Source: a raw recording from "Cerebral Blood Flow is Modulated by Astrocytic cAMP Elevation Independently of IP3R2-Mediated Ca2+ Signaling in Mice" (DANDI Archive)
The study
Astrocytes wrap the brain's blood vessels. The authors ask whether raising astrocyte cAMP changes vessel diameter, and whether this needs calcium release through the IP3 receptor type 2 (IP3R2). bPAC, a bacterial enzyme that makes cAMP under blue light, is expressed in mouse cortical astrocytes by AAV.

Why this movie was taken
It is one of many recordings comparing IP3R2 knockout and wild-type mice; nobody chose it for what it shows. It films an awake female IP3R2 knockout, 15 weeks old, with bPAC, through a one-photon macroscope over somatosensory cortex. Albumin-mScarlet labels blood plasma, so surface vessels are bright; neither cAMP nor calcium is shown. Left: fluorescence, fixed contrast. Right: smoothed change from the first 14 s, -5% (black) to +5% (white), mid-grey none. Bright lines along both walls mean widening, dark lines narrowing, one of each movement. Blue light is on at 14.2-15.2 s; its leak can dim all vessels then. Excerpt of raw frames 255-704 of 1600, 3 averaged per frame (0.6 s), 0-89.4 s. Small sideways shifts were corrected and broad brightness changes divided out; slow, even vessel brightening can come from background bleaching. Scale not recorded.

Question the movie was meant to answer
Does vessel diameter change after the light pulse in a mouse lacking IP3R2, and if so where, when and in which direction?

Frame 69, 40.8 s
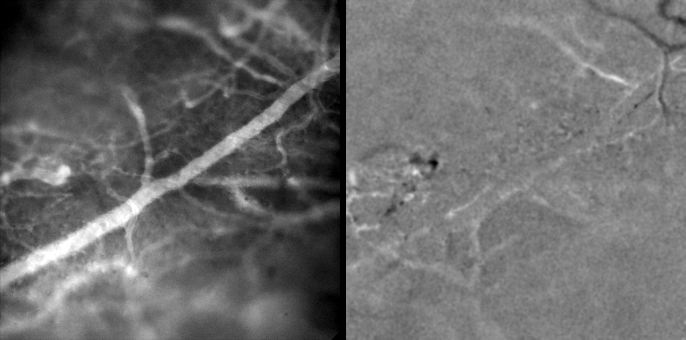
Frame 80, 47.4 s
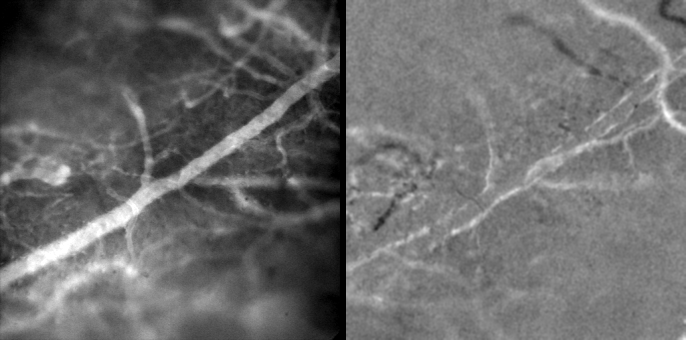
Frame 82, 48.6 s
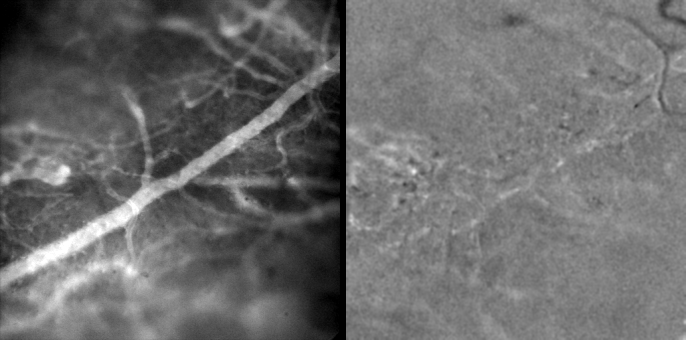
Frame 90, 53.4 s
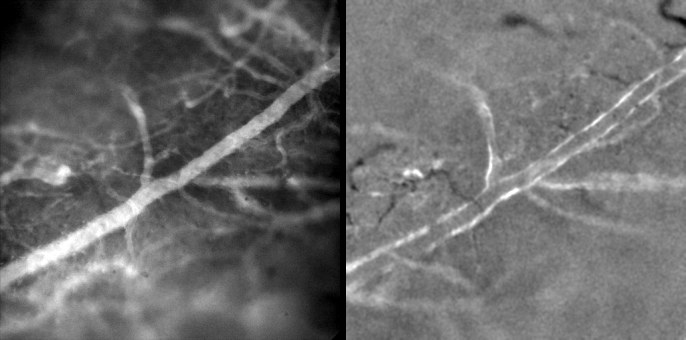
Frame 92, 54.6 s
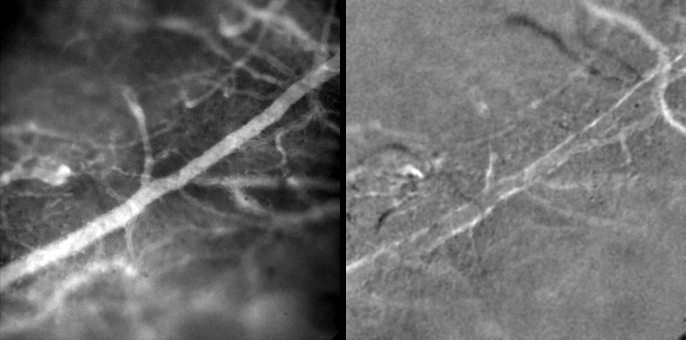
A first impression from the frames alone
Dilations recur and grow for more than a minute after the pulse. Seen: upper-trunk peaks of about 6% (33.0 s), 5% (36.6 s), 3% (47.4 s), 6% (53.4 s), 8% (61.2 s), 9% (72.0 s) and 14-16% (78.0-79.8 s), each returning near baseline. Nothing this large occurs in the 14 s before light. Inference: the trend may be chance, rising arousal or more movement. A less obvious possibility is that the pulse leaves baseline calibre unchanged but raises the gain of vasomotion, for instance through slow astrocyte or metabolic effects of cAMP. An analysis of mean diameter alone would miss that.

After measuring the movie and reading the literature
Repeated artery dilations, probably ordinary spontaneous events
After a brief blue flash, a brain-surface artery in one awake mouse widened seven times, by 4 to 14%, but the build-up in size is not statistically secure, appears significantly in none of five other movies, and cannot be tied to the flash; its cause is untested.

Three tests this claim needs cannot be run here: the 51 s of record before the excerpt, opsin-free or no-light trials, and filmed behaviour. The movement test that could be run did not come out clearly.

What is seen: the artery truly widens. All seven listed peaks are present, 4.1 to 14.5%, from an unchanged baseline, against at most 3.0% in 14 s before light. Both walls move outward, trunk and branches agree, and neither blur nor drift imitates it.

What is not secure is growth. The first peak after the pulse, 7.6% at 16.2 s, exceeds the next three listed. Across five vessel segments the upward order is always positive, but at the main peak criterion significant in none, with or without the last bout; a looser criterion makes two of five significant. Spectrum-preserving surrogates give p = 0.15 for the rise in variability, 0.09 for the largest peak and 0.028, uncorrected, for the trend. After 82 s the vessel is as quiet as before light, which fits a lasting gain change poorly but not a brief one.

Five other recordings all have later dilations; none shows significant growth (0 of 5), and variability after light ranges from 0.91 to 2.36 times that before. Against my reading, later maxima exceed pre-light ones in five of six movies counting this one, though the later window is five times longer.

Could movement or arousal explain the events? Whisking alone dilates arterioles 8-11% in awake mice, and fidgeting is a known driver. Here, above-threshold image motion precedes the largest later dilation in five of six movies, one of them with a near-zero threshold. But over all 63 peaks only 22 follow motion, above chance in no movie, and motion explains 16% of main-movie variance from 21 to 75 s. The images were already shift-corrected and whiskers unseen, so this test is weak both ways. The cause stays untested; ordinary spontaneous dilation is the simplest inference.

The immediate response, in five of six movies, resembles that in opsin-free mice of a similar preparation, attributed to startle. That paper, PMC10487464, is the nearest one opened: it compared vasomotion variability before and after stimulating a different astrocyte opsin and found no change.

Processing: averaging three raw frames cannot create these 2-4 s events. Shift correction and background division cannot give opposite wall motions of this form (inference). Excerpting matters: showing 14 s before and 74 s after light biases any before/after comparison toward larger events afterwards. Width is measured in the projected plane, so depth changes are not seen.

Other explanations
1. Light/cAMP transiently raises vasomotion gain (about 6%). For: SD ratio 2.19, flat baseline, trend p = 0.028 in surrogates, 0.006-0.07 in some segments, larger later maxima in 5 of 6 movies. Against: quiet again after 82 s, no growth in five others, ratio 0.91 in one KO. 
2. The LED leaves the mouse more aroused for a minute (about 15%). For: dilation within 2 s of light in 5 of 6 movies (7.6-18.8%; none, 0.8%, in one wild type); opsin-free mice of a related study dilate 17.9% to an LED, attributed to startle. Against: mean image motion barely rises (0.071 to 0.087). 
3. Movement/defocus artefact (<2%): excluded by symmetric walls, edge slope and blur control. 
4. Fixed outside event near 77 s (about 2%): motion rises at 77.4 s in 2 of 2 recordings of this mouse; not obvious in the other four, no light-like lumen dimming.

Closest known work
Nearest: PMC10487464 (opened). Same: albumin-mScarlet, thinned skull, awake macroscope, blue LED; diameter mean and coefficient of variation over 10 min before and after stimulation unchanged in opsin and control mice. Differs: Gq opsin (Opto-alpha1AR), not bPAC; no IP3R2 knockout; not the first 75 s after one pulse. 
PMC7758068 (opened): whisking and arousal dilations of similar size; no optogenetics. 
PMC8802326 (opened): fidgeting drives much spontaneous haemodynamic signal; review. 
PMC7556878 (opened): locomotion dilates awake arterioles about 20%. 
PMC5290324 (opened): blue light alone dilates vessels in naive anaesthetised mice; immediate response only. 
PMC11023696 (abstract only): visual entrainment of vasomotion; different stimulus. 
Left as new: only an untested possibility that cAMP briefly raises vasomotion amplitude.

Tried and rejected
Blur as cause (no). Lumen dimming at 78 s as sign of a second light (none). Head motion from camera dust spots (spots disagree, not used for conclusions). Motion before peaks as general explanation (not above chance in 0 of 6 movies; motion was already corrected, and one wild type's threshold was degenerate at 0.050). Vein trace in the same-mouse movie (swings to -15%, unreliable). Scripts that failed and were rerun: checks.

